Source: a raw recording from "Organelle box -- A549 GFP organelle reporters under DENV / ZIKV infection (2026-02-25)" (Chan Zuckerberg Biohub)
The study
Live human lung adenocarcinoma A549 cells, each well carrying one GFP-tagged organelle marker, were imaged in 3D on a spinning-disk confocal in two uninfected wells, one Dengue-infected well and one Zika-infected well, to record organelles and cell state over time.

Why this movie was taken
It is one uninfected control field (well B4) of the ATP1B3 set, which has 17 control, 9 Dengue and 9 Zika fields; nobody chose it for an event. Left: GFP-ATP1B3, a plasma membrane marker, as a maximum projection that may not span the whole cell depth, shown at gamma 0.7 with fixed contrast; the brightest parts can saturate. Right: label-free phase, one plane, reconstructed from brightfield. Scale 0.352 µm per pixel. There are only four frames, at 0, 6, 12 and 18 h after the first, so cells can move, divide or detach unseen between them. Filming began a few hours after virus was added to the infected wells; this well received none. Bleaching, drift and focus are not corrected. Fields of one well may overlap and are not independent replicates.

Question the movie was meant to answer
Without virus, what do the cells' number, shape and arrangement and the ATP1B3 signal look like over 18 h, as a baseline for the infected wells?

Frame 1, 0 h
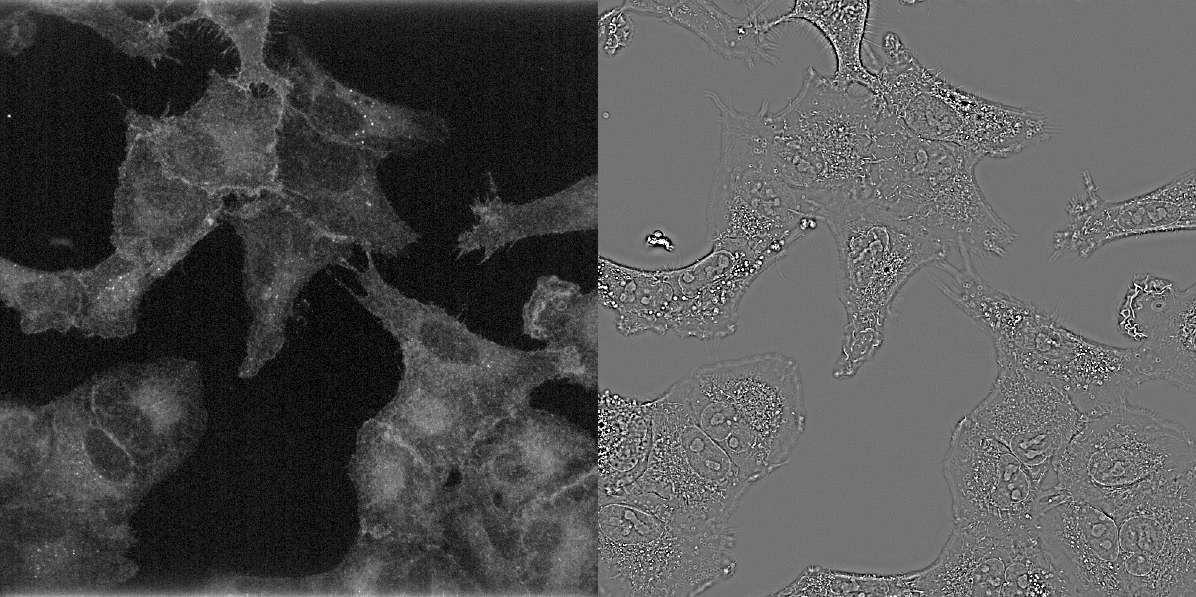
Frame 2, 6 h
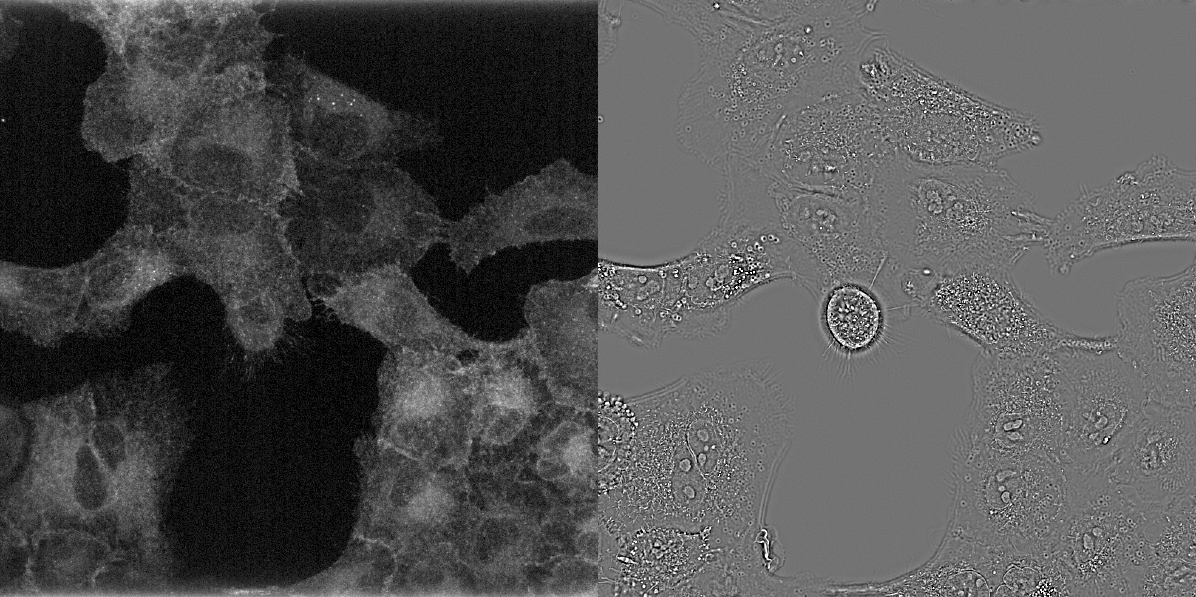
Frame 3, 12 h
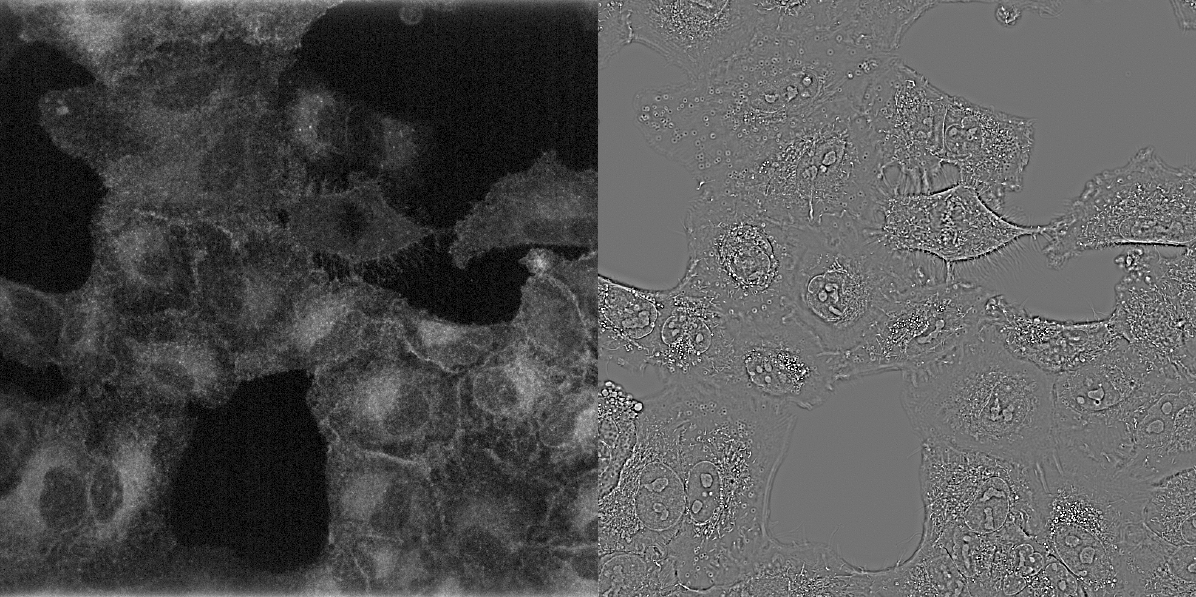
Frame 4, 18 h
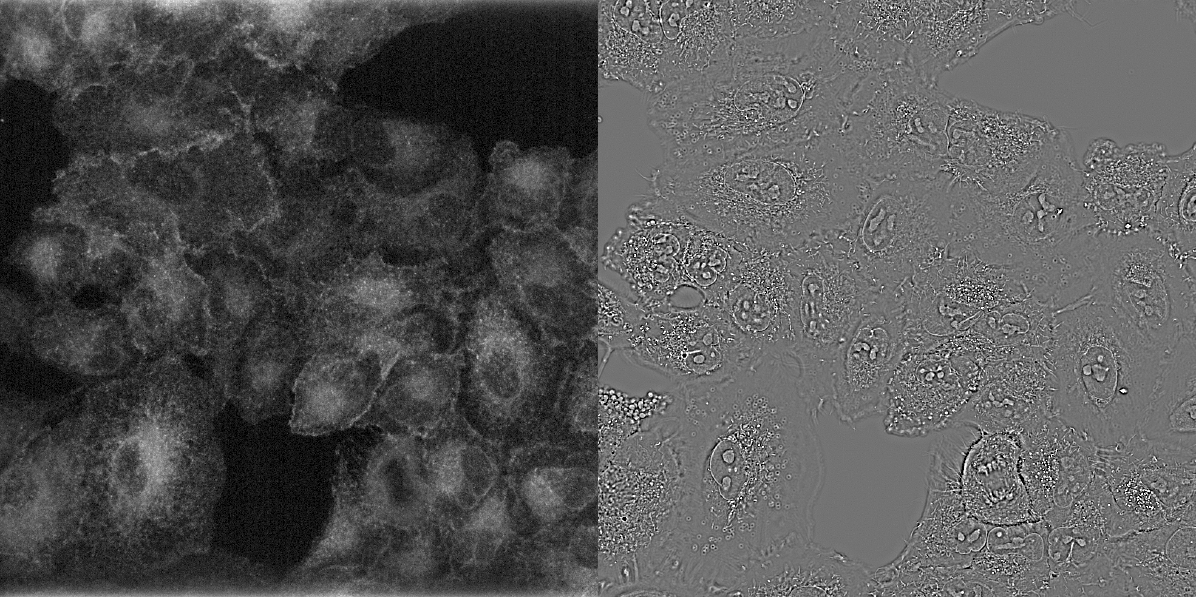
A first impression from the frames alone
Cell number alone may account for the filling; mean area per cell hardly changes. My notes credited spreading, crawling and division. Cover rises from about 54% to 83%, and the eye count from roughly two dozen to the upper thirties. Both grow about 1.5-fold, so covered area per cell is nearly constant. Individual cells clearly change shape, but average spreading may not be needed: daughters may simply regain a set area and pass the gain to the margin. A rise of this size in 18 h is also plausible for A549 division without much entry from outside. Counts by eye with edge cells are rough, so this is an inference.

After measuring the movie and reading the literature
More cells explain most of the filling
As uninfected lung cancer cells filled their dish, cell number rose almost as fast as covered area in three of four fields, but the fourth field and the few cells followed closely show that spreading also took part.

The first reader proposed that this control field fills because there are more cells, not because the average cell gets larger. Two tests that would decide it, a division block and closed lineages, cannot be run on four frames 6 h apart. What can be checked is the arithmetic, and for this field it holds from start to end.

Covered area rises from 54% to 85% over 18 h. Nuclei marked by eye rise from 20 to 32, or 25 to 37 with doubtful edge cells. Area per cell is 1090 um2 at 0 h and 1142 um2 at 18 h, but about 1285 um2 between, so it is not shown to be steady throughout.

Three other controls were counted at 0 and 18 h. In 3 of 4 fields overall, area per cell changes by 7% or less; in the sparsest it rises 32%. Cropping harder was a check on edge cells and partly went against the claim: the main field stays at x0.94-0.99, but the interior of uninfected2_0 falls to about x0.8 and the sparsest field rises further. Small windows hold few nuclei, and a 10% count error alone gives 0.79-1.39 for the main field. A flat whole-field mean may therefore partly hide crowding in the centre and spreading at the margin.

Spreading is visible in both cases followed. A nearly isolated cell enlarged from 1193 to 1406 um2, was a pair at 12 h, and its daughters enlarged from about 865 to 1048 um2 each; phase alone gives the same course. A two-cell island enlarged by 29% in 6 h by GFP. Keeping the mean constant across divisions is thus not the same as not spreading: number can account for the total while spreading lets new cells occupy the space.

The source of the added cells is inferred. Mitotic figures are visible, nuclei are gained in the interior as well as at the edge, and the implied doubling time of 27-31 h is slower than the 19 h published for tracked A549 controls. Division could supply them all, but some nuclei near the top edge may have entered, and equal-density entry would leave the same ratio.

Projection and masking are unlikely to make the rise, since thresholds and phase agree. The record reports no such measurement. The nearest paper opened shows early colony growth set by proliferation, so what remains is a routine A549 baseline from four fields in two wells. Infected wells were not examined.

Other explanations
1. Entry across the frame edge. For: nuclei near the top-left edge at 18 h, and entry at equal density would give the same ratio. Interior gains do not exclude it, since entrants can push inward. Against: division alone is fast enough. About 15% that it is the main source.

2. Average spreading is a real part of the filling. For: uninfected1_6 x1.32 (x1.33-1.75 in smaller windows), spreading in 2 of 2 followed cases. Against: main field x0.94-1.05 in all windows. About 10% that it dominates in the main field; likely (about 60%) that it contributes materially in the sparse field, on one field.

3. Flat mean by cancellation: cells shrink in filled centres and spread at margins. For: uninfected2_0 x1.07 in the whole field but x0.78-0.81 in the interior. Against: main field x0.94-0.96 in the interior. About 35% that it contributes; not exclusive of the main account.

4. Artefact. A maximum projection can miss thin lamellae, a brighter GFP can enlarge a threshold mask, and a bright top and bottom band inflates plain GFP cover. GFP plus phase masks and three thresholds keep the rise in cover, and phase alone reproduces the isolated-cell growth. About 3% that it makes the rise. Count error, or binucleate cells, could hide or make a 20-40% change in area per cell in one field.

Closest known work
Nearest: PMC7174381 (opened, passages). Colony-growth model: early growth is exponential and fully characterised by the proliferation rate; it cites an MDCK experiment with the same early regime (Puliafito 2012, not opened). Same: growth set by number while contact inhibition is weak. Differs: simulation and MDCK.

PMC4487325 (opened, passages): confluence area correlates with counts (Spearman 0.99) in OVCAR8 and UPN251. Differs: other lines, rank correlation, not area per cell.

PMC13494834 (opened, passages): MDCK monolayers of differing density converge to the same final size and density. Differs: confined, dense colonies.

PMC6039982 (opened, passages): A549 control doubling time 19 h. No cover measured.

PMC12162329 (opened, passages): A549 gap closure with mitomycin C. Differs: scratch in a confluent layer; passages read do not give division's share.

Left as new: only an A549 area-per-cell baseline from four fields.

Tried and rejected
Plain GFP thresholds for cover: the bright top and bottom band joined the mask. Phase texture alone: misses thin lamellae. The two were combined and the border cropped. Automatic nuclear segmentation was not attempted, as nuclei are faint GFP shadows and phase rings. Smaller windows were run as an edge test and partly went against a flat mean. The phase-only area of the two-cell island failed. My first statement that no density shrinkage is seen is withdrawn, as is a suggestion about using cover in infected wells, which were not opened.

